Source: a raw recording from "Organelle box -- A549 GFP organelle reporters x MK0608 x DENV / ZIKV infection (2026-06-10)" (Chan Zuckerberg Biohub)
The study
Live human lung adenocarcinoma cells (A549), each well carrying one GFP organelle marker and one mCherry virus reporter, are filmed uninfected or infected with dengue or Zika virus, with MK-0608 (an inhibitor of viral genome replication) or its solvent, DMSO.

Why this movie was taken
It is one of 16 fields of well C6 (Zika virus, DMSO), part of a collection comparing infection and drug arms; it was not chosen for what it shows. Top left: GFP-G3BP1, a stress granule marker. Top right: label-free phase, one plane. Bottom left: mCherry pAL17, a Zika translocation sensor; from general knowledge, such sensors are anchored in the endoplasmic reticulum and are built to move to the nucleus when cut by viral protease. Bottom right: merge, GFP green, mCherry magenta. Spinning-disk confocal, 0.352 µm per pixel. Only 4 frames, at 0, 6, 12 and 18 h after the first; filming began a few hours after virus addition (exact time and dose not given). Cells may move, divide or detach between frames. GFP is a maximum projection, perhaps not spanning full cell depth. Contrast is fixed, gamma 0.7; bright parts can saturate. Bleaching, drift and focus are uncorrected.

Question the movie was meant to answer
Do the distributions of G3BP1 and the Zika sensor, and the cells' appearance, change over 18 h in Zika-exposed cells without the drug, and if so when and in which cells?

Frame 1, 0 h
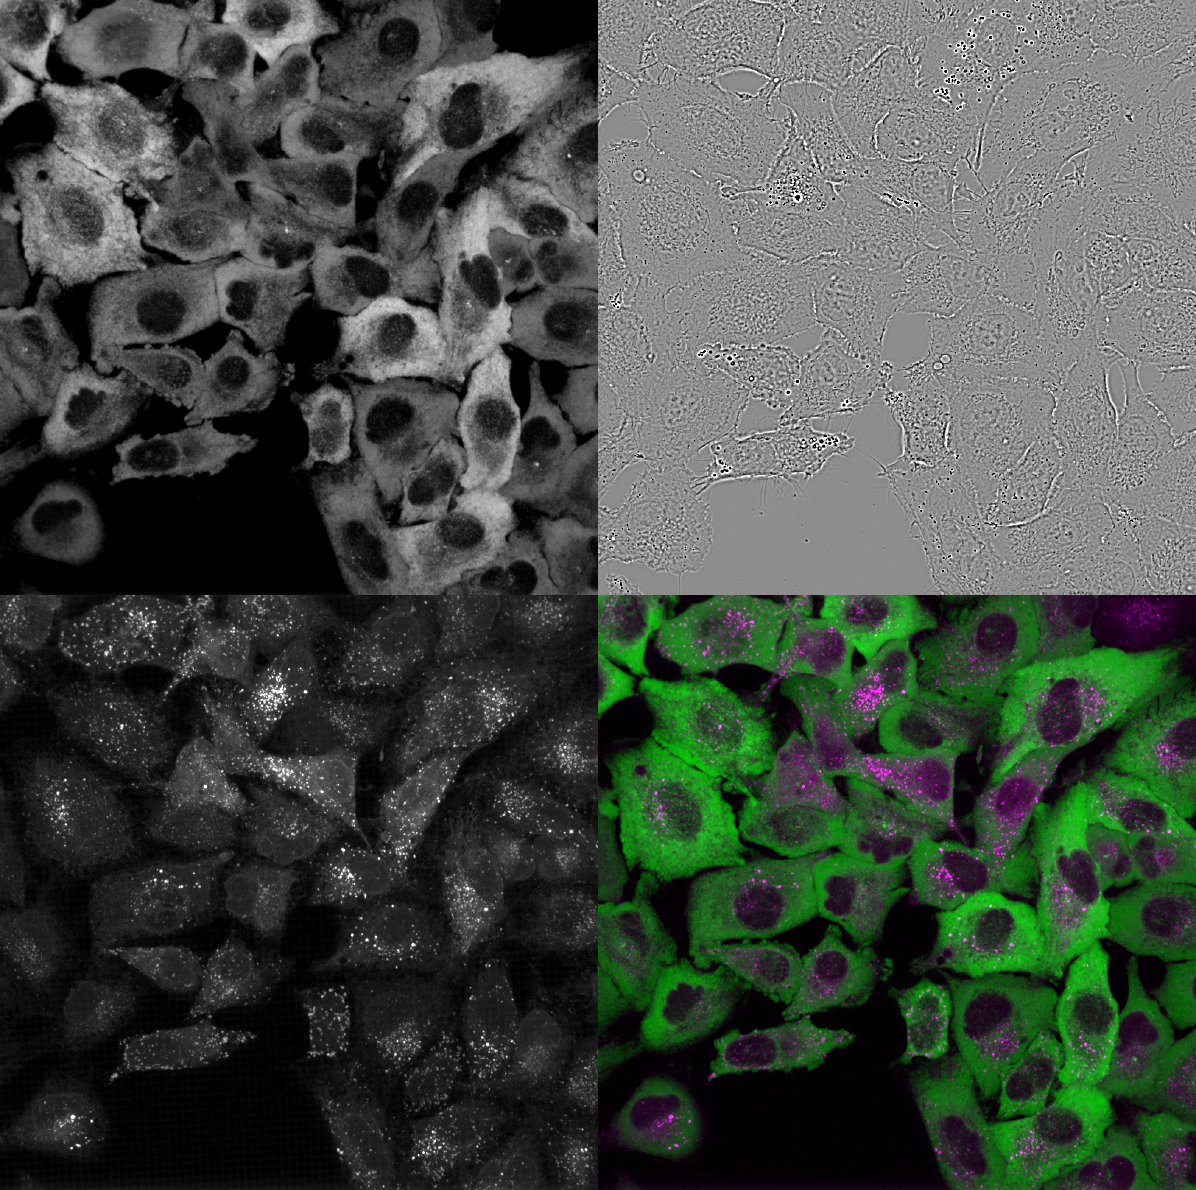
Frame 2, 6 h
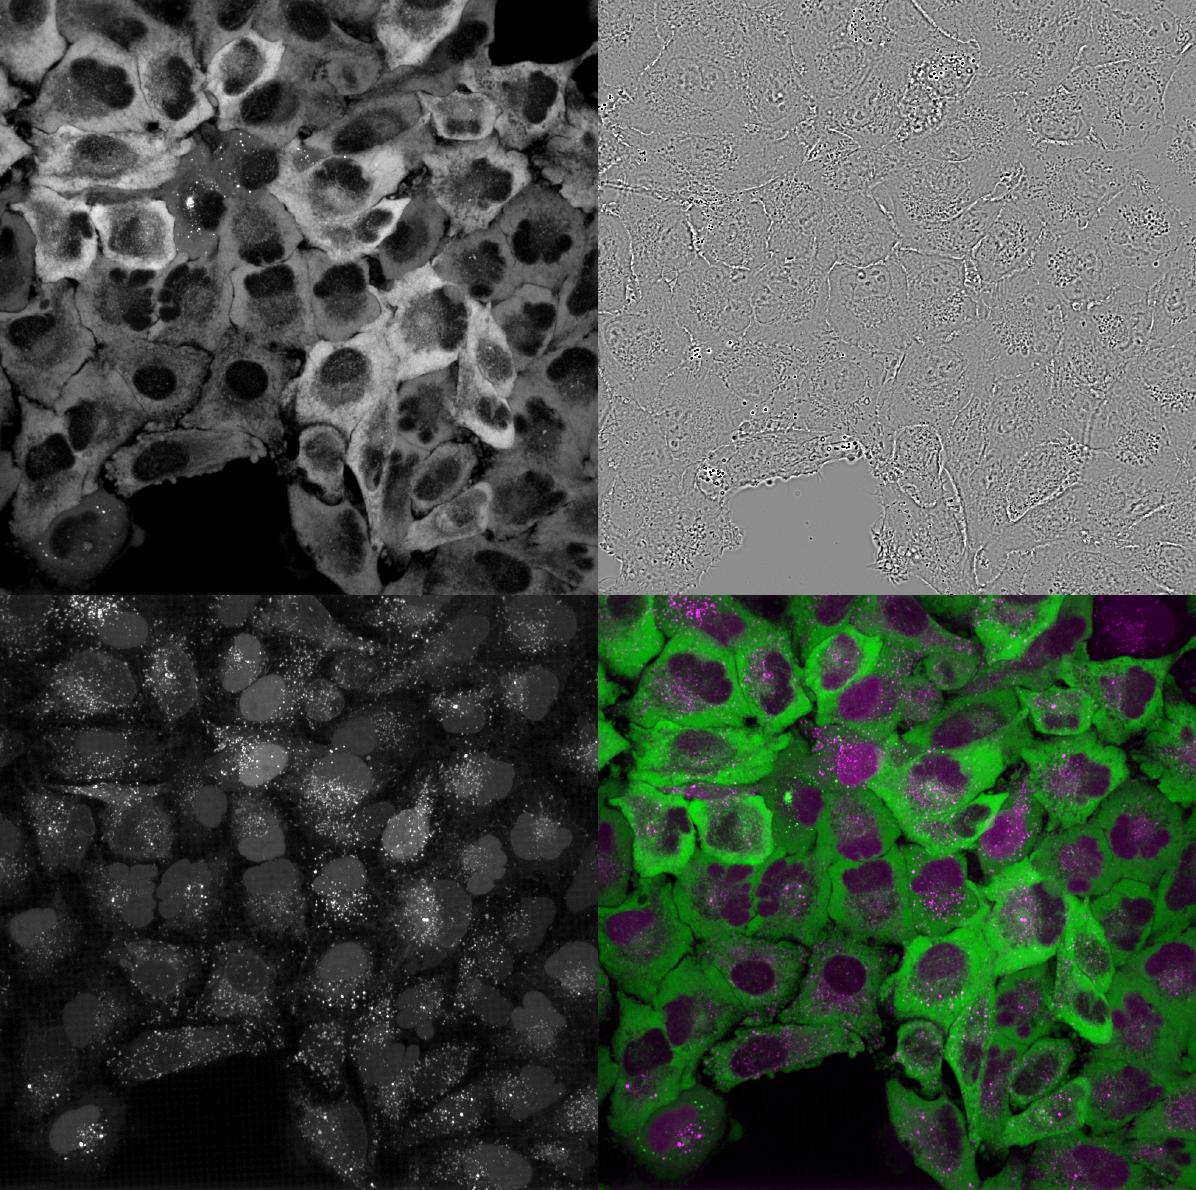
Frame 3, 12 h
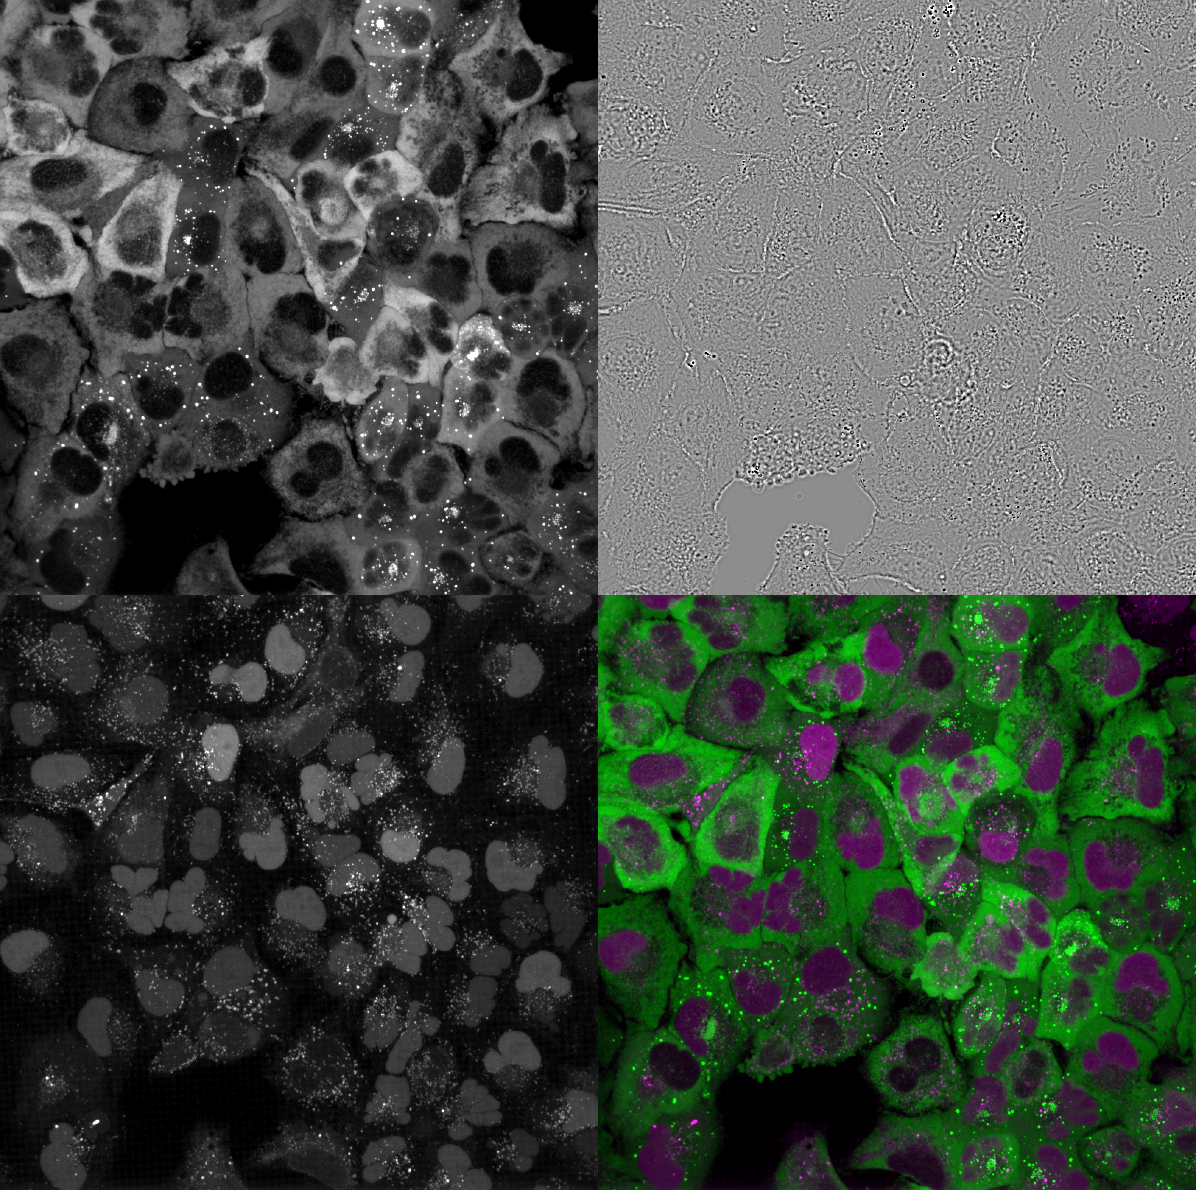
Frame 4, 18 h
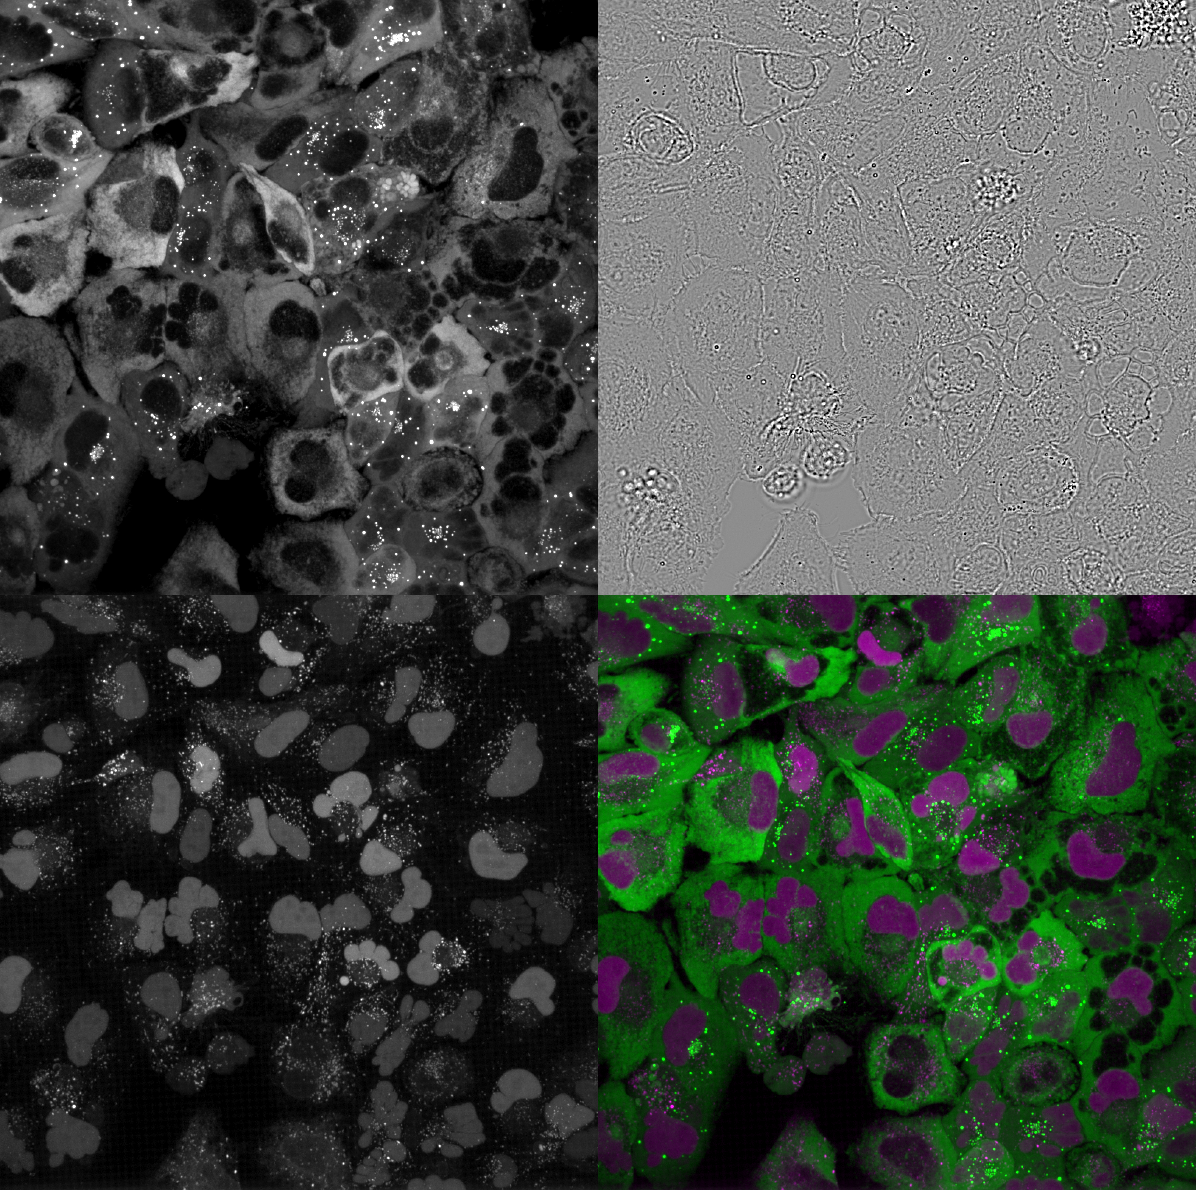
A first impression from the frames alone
The earliest condensing cells appear to keep G3BP1 foci for about 12 h without vacuolating or collapsing. Frames: two adjacent dim cells have bright foci at 6 h. Cells with the same dim, smooth cytoplasm and round foci sit in the same place at 12 and 18 h, still attached and without large vacuoles, while cells to their right fill with vacuoles. Established: classical stress granules often dissolve or cycle within hours, whereas RNase L-dependent bodies form after widespread mRNA decay. Inference: if these are the same cells, early condensation marks a slow or non-vacuolating course, perhaps because RNA decay or translational arrest limits the viral protein load on the ER. The foci could also dissolve and re-form between frames.

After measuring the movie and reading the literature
Early G3BP1 spots persist; no proven protection
Two Zika-exposed lung cells with bright G3BP1 spots at 6 h are very probably the same attached, spot-bearing cells at 12 and 18 h, but keeping spots is usual in this well, at least two other spot-bearing cells collapse, and no test shows that early spots mark a slower course.

What could not be tested comes first. Whether early foci slow the course of infection needs time from sensor translocation to vacuolation or death per cell, and knockouts. Four frames 6 h apart cannot give it, and the substitutes available give no support.

The observation holds for 2 of 2 cells. Two dim neighbours carry bright round foci at 6 h, and cells with the same look sit slightly displaced at 12 and 18 h. The upper nucleus stays among the brightest in sensor signal (rank 2, 2, 1); the lower keeps a mid-level signal and nearly constant area; two lobed neighbours serve as landmarks. They are very probably the same cells, without rounding or large vacuoles. Behaviour between frames is unseen.

Persistence is common, not special to the pair. In four fields of one well, 92 of 110 automatically linked foci-positive cells at 12 h are positive at 18 h, against 31 of 98 negatives; pairing each cell with a wrong neighbour cuts the odds ratio from 11 to 2.1. Eighteen of 110 lose the call. By eye, 8 of 10 early cells probably persist and 2 are ambiguous.

Protection is not shown. At least two foci-bearing cells collapse between 12 and 18 h. Cells not found again at 18 h number 19 of 93 with foci and 20 of 93 without; from 6 to 12 h, 4 of 23 and 28 of 147, a crude and weak proxy. Infected neighbours without foci also stay intact.

One result favours the first reader. Many apparent vacuoles are nuclear lobes, but four cells in this field have true large vacuoles, and all four had nuclear sensor and no foci at 12 or 18 h. Against about 24 foci-negative and 29 foci-positive linked cells this is borderline (p about 0.04), chosen after seeing the data, clustered, and absent from the other three fields. It concerns foci in general, not early foci. My automated vacuole score failed its uninfected control.

Projection and gamma may alter counts or merge overlapping cells, but not explain foci near-absent from the uninfected field. In one MK-0608 field foci appear only at 18 h.

Granule type is inferred. A549 cells form small RNase L-dependent bodies after dsRNA (PMC7008361), and Zika activates RNase L in them (PMC10830107). Dengue RNA and protein largely escape RNase L (PMC8177694), which weighs against the proposed mechanism. In Huh7 cells, dengue granules oscillate sporadically (PMC5225315). I found no printed 12 h per-cell record for Zika, but this is a modest extension of known biology.

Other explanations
1. Early condensation marks a slow or non-vacuolating course, about 10%. For: 4 of 4 large-vacuole cells were infected and foci-free. Against the linked main-field counts at 12 h (24 foci-negative, 29 positive), 4/24 versus 0/29 gives p about 0.04 by hand arithmetic; that is post hoc, unblinded, in one field with neighbouring cells, and links of these four were not checked in the table. Against: foci cells collapse, loss is equal, and none of it concerns early foci specifically. The decisive time-to-event test cannot be run on four frames.
2. Different cells at 12 and 18 h, about 5%. Against: sensor brightness, nuclear area, landmarks, and the wrong-neighbour control.
3. Foci dissolve and re-form between frames: about 25% that some cycling occurs; cannot be tested at 6 h spacing.
4. Artefact, under 3%. Maximum projection can merge foci from different depths or overlapping cells and miss foci outside the stack, so counts are approximate; gamma, fixed contrast and saturation can exaggerate brightness. None of this makes foci in infected but not uninfected fields. Single-plane phase cannot settle vacuoles; a projection could also hide small ones.
5. G3BP1-GFP overexpression prolongs foci: untested.

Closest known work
Nearest opened: PMC7008361 (passages read). A549 cells form small round RNase L-dependent bodies after poly(I:C); GFP-G3BP1 live imaging in U-2 OS shows them associated with P-bodies for over 30 min. Same: cell type (first part) and small round G3BP1 foci. Different: dsRNA not Zika, no 12 h per-cell fate. What is left as new is only per-cell recurrence of foci over 12 h in Zika infection.
PMC10830107 (passages read): Zika activates RNase L in A549; in RNase L-knockout A549, 10% of Zika-infected cells have stress granules at 24 h. Fixed cells.
PMC8177694 (passages read): most dengue-infected A549 cells activate RNase L, while dengue mRNA and protein largely escape; weighs against RNA decay lowering viral protein load. Dengue, fixed cells.
PMC5225315 (passages read): dengue in Huh7 gives few, sporadically oscillating stress granules (citing Ruggieri 2012, not opened).
PMC6613768 (passages read): Zika and stress granule proteins in Huh7; fixed cells, no fate.
PMC9555206 (search abstract only): Zika-induced vacuoles as a paraptosis signature in neural progenitors; no G3BP1.

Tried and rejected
Automated vacuole detection: invalid, fires at least as often in uninfected cells (33 at 18 h against 12-23 per infected field); its null association with foci (OR 1.6 at 12 h, p=0.15; OR 0.97 at 18 h, p=1.0) is reported but counts neither way. First focus detector: rejected, fires on speckle (307-489 per uninfected frame); stricter version leaves 58-83 and 1-6 false positive territories per uninfected frame at the 5-foci threshold. Linked 6-12 h tables (positives persisting: 20/25, 11/13, 5/5 at thresholds 5, 8, 12) agree but are small, and the first is near the noise floor. Nuclear mCherry, foci-positive against negative: 0.121 vs 0.095 at 12 h (p=0.0006), 0.121 vs 0.091 at 18 h (p=0.07), 0.092 vs 0.087 at 6 h (p=0.07); an uninfected field shows a similar gap at 18 h (p=0.004), so not interpreted. Field C_6_5 alone is uninformative for persistence contrast, since 11 of 14 foci-negative cells become positive. Visual scoring by one unblinded reader.

